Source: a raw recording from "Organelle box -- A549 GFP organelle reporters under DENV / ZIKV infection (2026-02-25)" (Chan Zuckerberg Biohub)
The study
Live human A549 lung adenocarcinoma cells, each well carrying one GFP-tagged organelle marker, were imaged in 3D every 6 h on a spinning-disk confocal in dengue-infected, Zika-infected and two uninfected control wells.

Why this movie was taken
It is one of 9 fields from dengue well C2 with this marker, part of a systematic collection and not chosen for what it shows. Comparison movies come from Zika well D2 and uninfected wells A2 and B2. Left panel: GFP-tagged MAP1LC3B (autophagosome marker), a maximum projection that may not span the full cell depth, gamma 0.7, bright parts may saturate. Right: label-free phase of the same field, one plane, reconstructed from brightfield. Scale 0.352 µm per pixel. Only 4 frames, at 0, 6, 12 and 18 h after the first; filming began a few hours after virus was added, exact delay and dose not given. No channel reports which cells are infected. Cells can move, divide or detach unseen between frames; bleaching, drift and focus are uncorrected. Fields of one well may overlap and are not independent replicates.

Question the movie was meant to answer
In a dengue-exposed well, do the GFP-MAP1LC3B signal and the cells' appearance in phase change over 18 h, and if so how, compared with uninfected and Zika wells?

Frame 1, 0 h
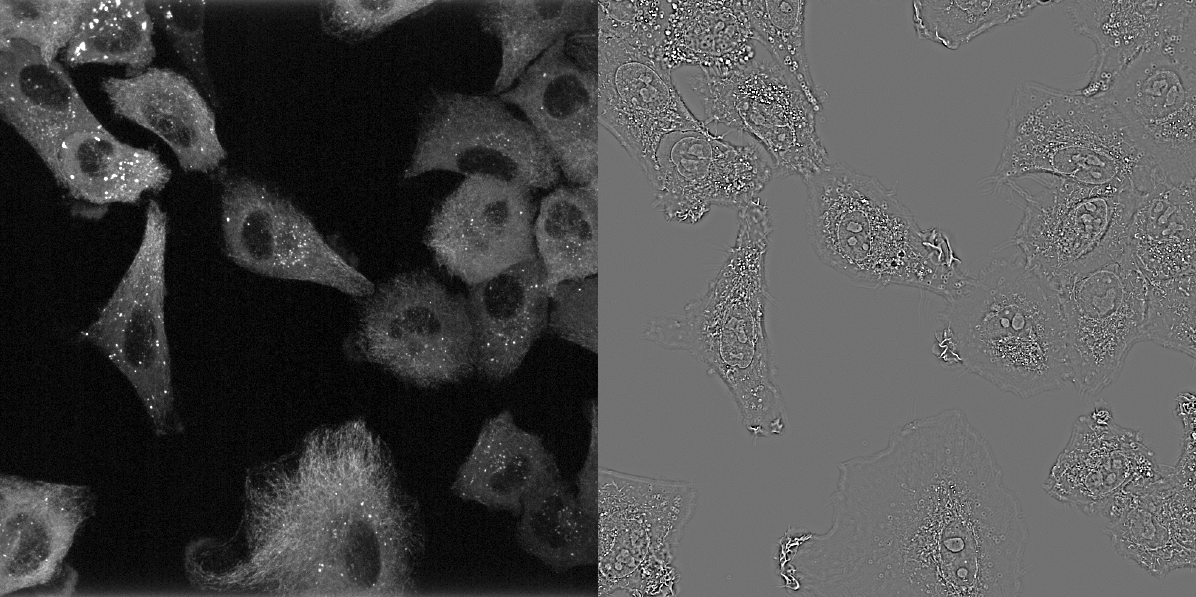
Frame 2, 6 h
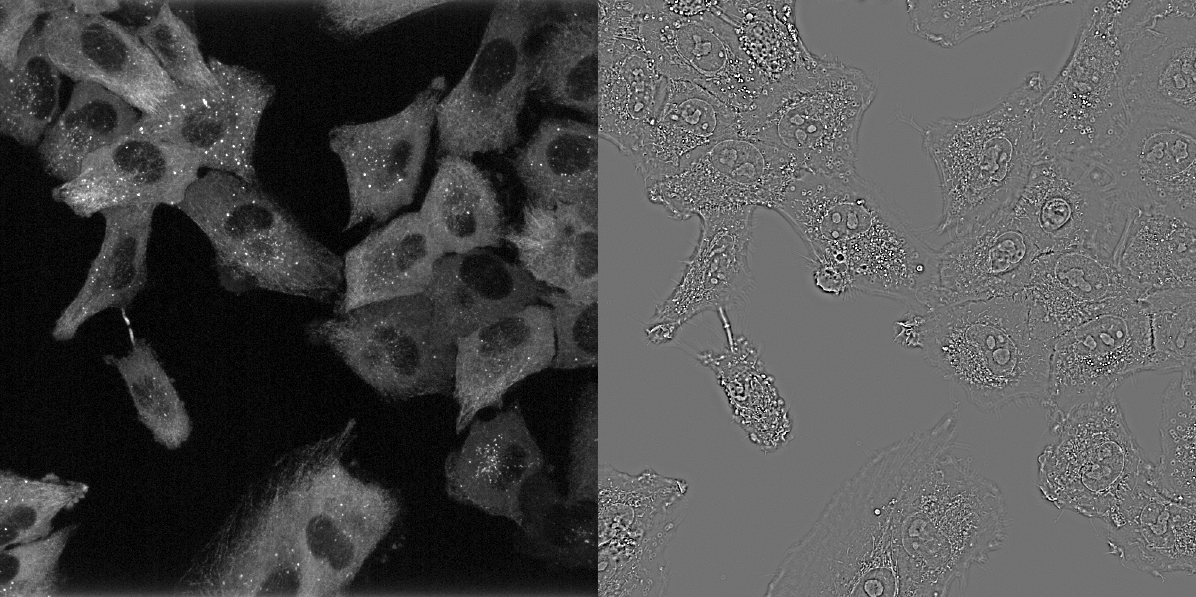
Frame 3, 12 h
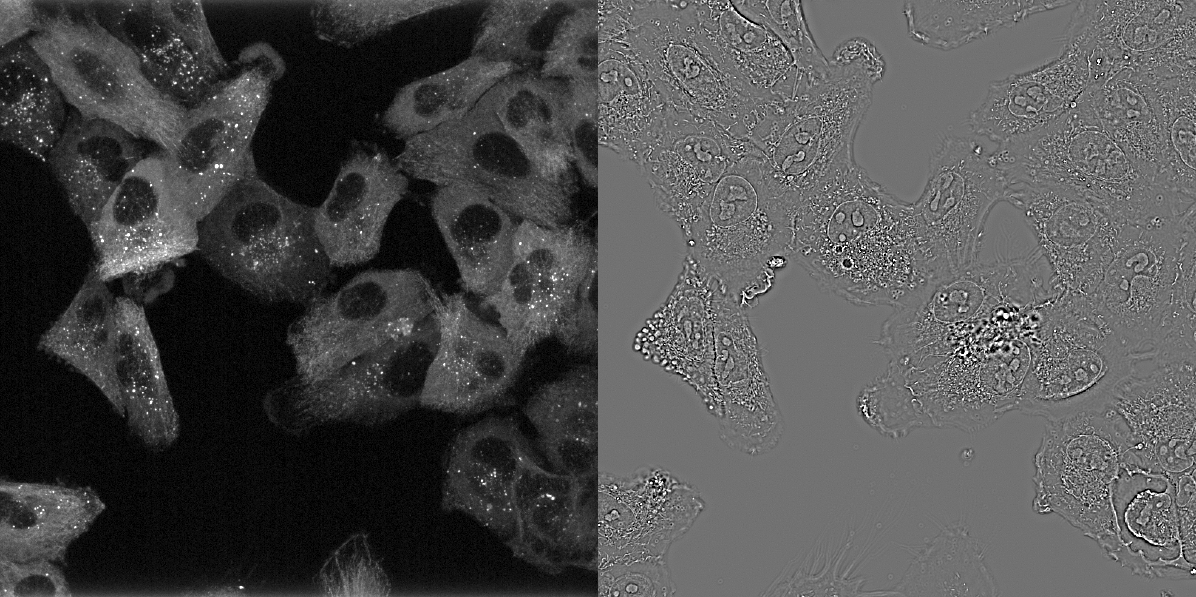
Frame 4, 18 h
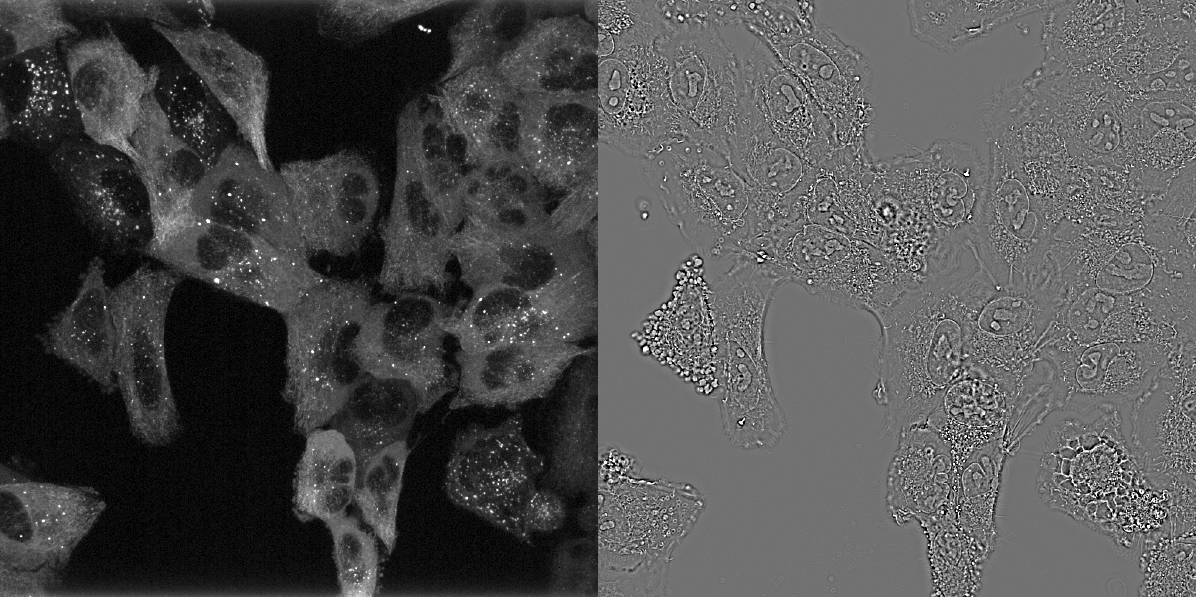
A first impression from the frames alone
A cell fills with reporter-free vacuole-like compartments while its LC3 puncta multiply and scatter. Seen: by 18 h phase shows a honeycomb of coarse compartments around the nuclear region, GFP-MAP1LC3B is dark in them and forms no bright rim, and small puncta are spread through the whole cell rather than gathered beside the nucleus. Neighbours do not show this. Known: LC3 coats autophagosomes and also single membranes in non-canonical conjugation, so large uncoated compartments suggest another origin, such as swollen ER, endosomes or macropinosomes. Inference: autophagy may be responding to the swelling, or both may follow from failed lysosomal or ER homeostasis. Similar compartments in Zika cells and their apparent absence in the uninfected fields examined make a flavivirus effect possible, but this is one cell with no infection label.

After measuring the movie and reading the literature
Late vacuole-filled cells in dengue and Zika wells
By 18 hours one cell in this dengue field, about seven in a second dengue field and a few in a Zika field held large clear compartments, none were seen in a third dengue field or two uninfected fields, and the increase in autophagy-marker dots seen in the first cell did not go with them elsewhere.

What cannot be tested comes first: no channel reports infection, no marker identifies the compartments, and each virus has one well. Cause and origin are therefore inference.

A cell at the lower right of this dengue field looks ordinary at 0, 6 and 12 h and at 18 h shows a honeycomb of clear compartments, about 4-8 µm across, around its nuclear region. The first reader saw this correctly. Its GFP-LC3 puncta also rise, from 28 at 12 h to 77 at 18 h, and spread outward while diffuse signal falls; this survives four thresholds and outline jitter. That density is high for the field, but uninfected fields reach it too. Identity across 6 h gaps is inferred from position.

The claim that GFP is dark in the compartments could not be confirmed in this cell: only 4 of 7 sampled centres are darker than their walls, because puncta overlap them in the maximum projection. It holds in a second dengue field, DENV_3, where about seven cells have the same honeycomb at 18 h, none visible at 12 h, and 23 of 24 centres are darker. It also holds in a Zika field with fewer, larger vacuoles (7 of 7). I see no bright LC3 rim, but cannot exclude a faint one. DENV_7 shows no honeycomb, nor do two uninfected fields. Single-plane phase and projected GFP agree in DENV_3, so projection alone does not produce the honeycombs.

The link with autophagy fails. Only 1 of 7 honeycomb cells measured has high puncta density; six DENV_3 cells hold 6-20 per disc against a field median of 15, and the DENV_3 trio falls from 90 to 60 as vacuoles appear. Field-wide density is flat in the main field.

'Neighbours do not show this' needs correction: the adjacent cell has a crescent-shaped clear space at 12 h, and a small rounded body is near there at 18 h. An early vacuolated cell, cell-in-cell or a gap are all possible.

The best explanation is virus-associated vacuolization, perhaps dilated ER, of the paraptosis-like type reported for Zika; dengue is reported to vacuolate monocytes. Swollen endosomes or macropinosomes and a well effect remain open. No paper I found reports this dataset's vacuoles, so this is a new cell-type case of a known kind. Next: score all 36 fields blind and look at the NCLN (ER) reporter wells, where dilated ER should outline the vacuoles.

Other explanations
1. Swollen endosomes, lysosomes or macropinosomes with little LC3: about 30%. For: round, clear, some very large. Nothing here discriminates; untested.
2. Virus-independent stress, dying cells or a well effect: about 25%. For: one well per virus, clustering, absent in DENV_7, a collapsed-looking body beside the index cell. Against: absent in two uninfected wells filmed the same way; DENV_3 honeycomb cells keep clear nuclei and nucleoli.
3. Projection, overlap or reconstruction artefact: about 5% for the honeycombs, since the single-plane phase and the independent GFP channel agree in DENV_3 and Zika. More plausible for the 12 h crescent (gap or cell-in-cell).
4. LC3-coated giant vacuoles: under 10%. No bright rim seen; a faint coat cannot be excluded in a maximum projection.
5. For the puncta only: ordinary cell-to-cell variation or a change of focus or cell height at 18 h, about 40%. Uninfected fields reach the same local density. Against: the within-cell rise survives four thresholds and outline jitter.

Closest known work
Nearest opened: PMC6971992, review of ZIKV and the ER reporting ER-derived massive vacuolization and paraptosis-like death, citing Monel et al. 2017 EMBO J (not opened). Same: large late vacuoles in flavivirus-exposed cells. Differs: Zika, other cells, origin shown.
PMC9555206 (opened): 217 of 247 ZIKV-infected neural progenitors (88%) vacuole-positive; infection identified.
PMC7508361 (opened): vacuolization reminiscent of paraptosis in ZIKV-infected myoblasts.
PMC8121593 (opened): dengue-exposed blood monocytes vacuolate (82.5% against 24.1% in mock), linked to TNF-alpha; ER origin speculated. Same virus, different cells, no LC3 imaging found in the passages read.
PMC5710917 (opened): paraptosis-like vacuolation with LC3 puncta after a lectin, no virus.
PMC3848819 (opening only): dengue induces autophagy in cell lines and mice.
Left as new: live images of such cells in a dengue-exposed A549 well, without an obvious LC3 coat or a consistent puncta rise.

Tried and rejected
Two automatic phase-vacuole detectors. The loose one fired everywhere (333 objects in an uninfected 18 h field). The strict one gave 0-1 in uninfected fields and 12 in DENV_3 at 18 h, but found only one compartment of the index honeycomb, and scored DENV_7 (4 at 18 h, 5 at 6 h) and ZIKV_1 at 0 h (4). Neither is used for counts. The flood-region rim profile leaked in the main field (median region 57 µm²) and kept 1 Zika region; replaced by centre-to-wall sampling at hand-picked points. A minimum filter did not rescue the exclusion test in the index cell.

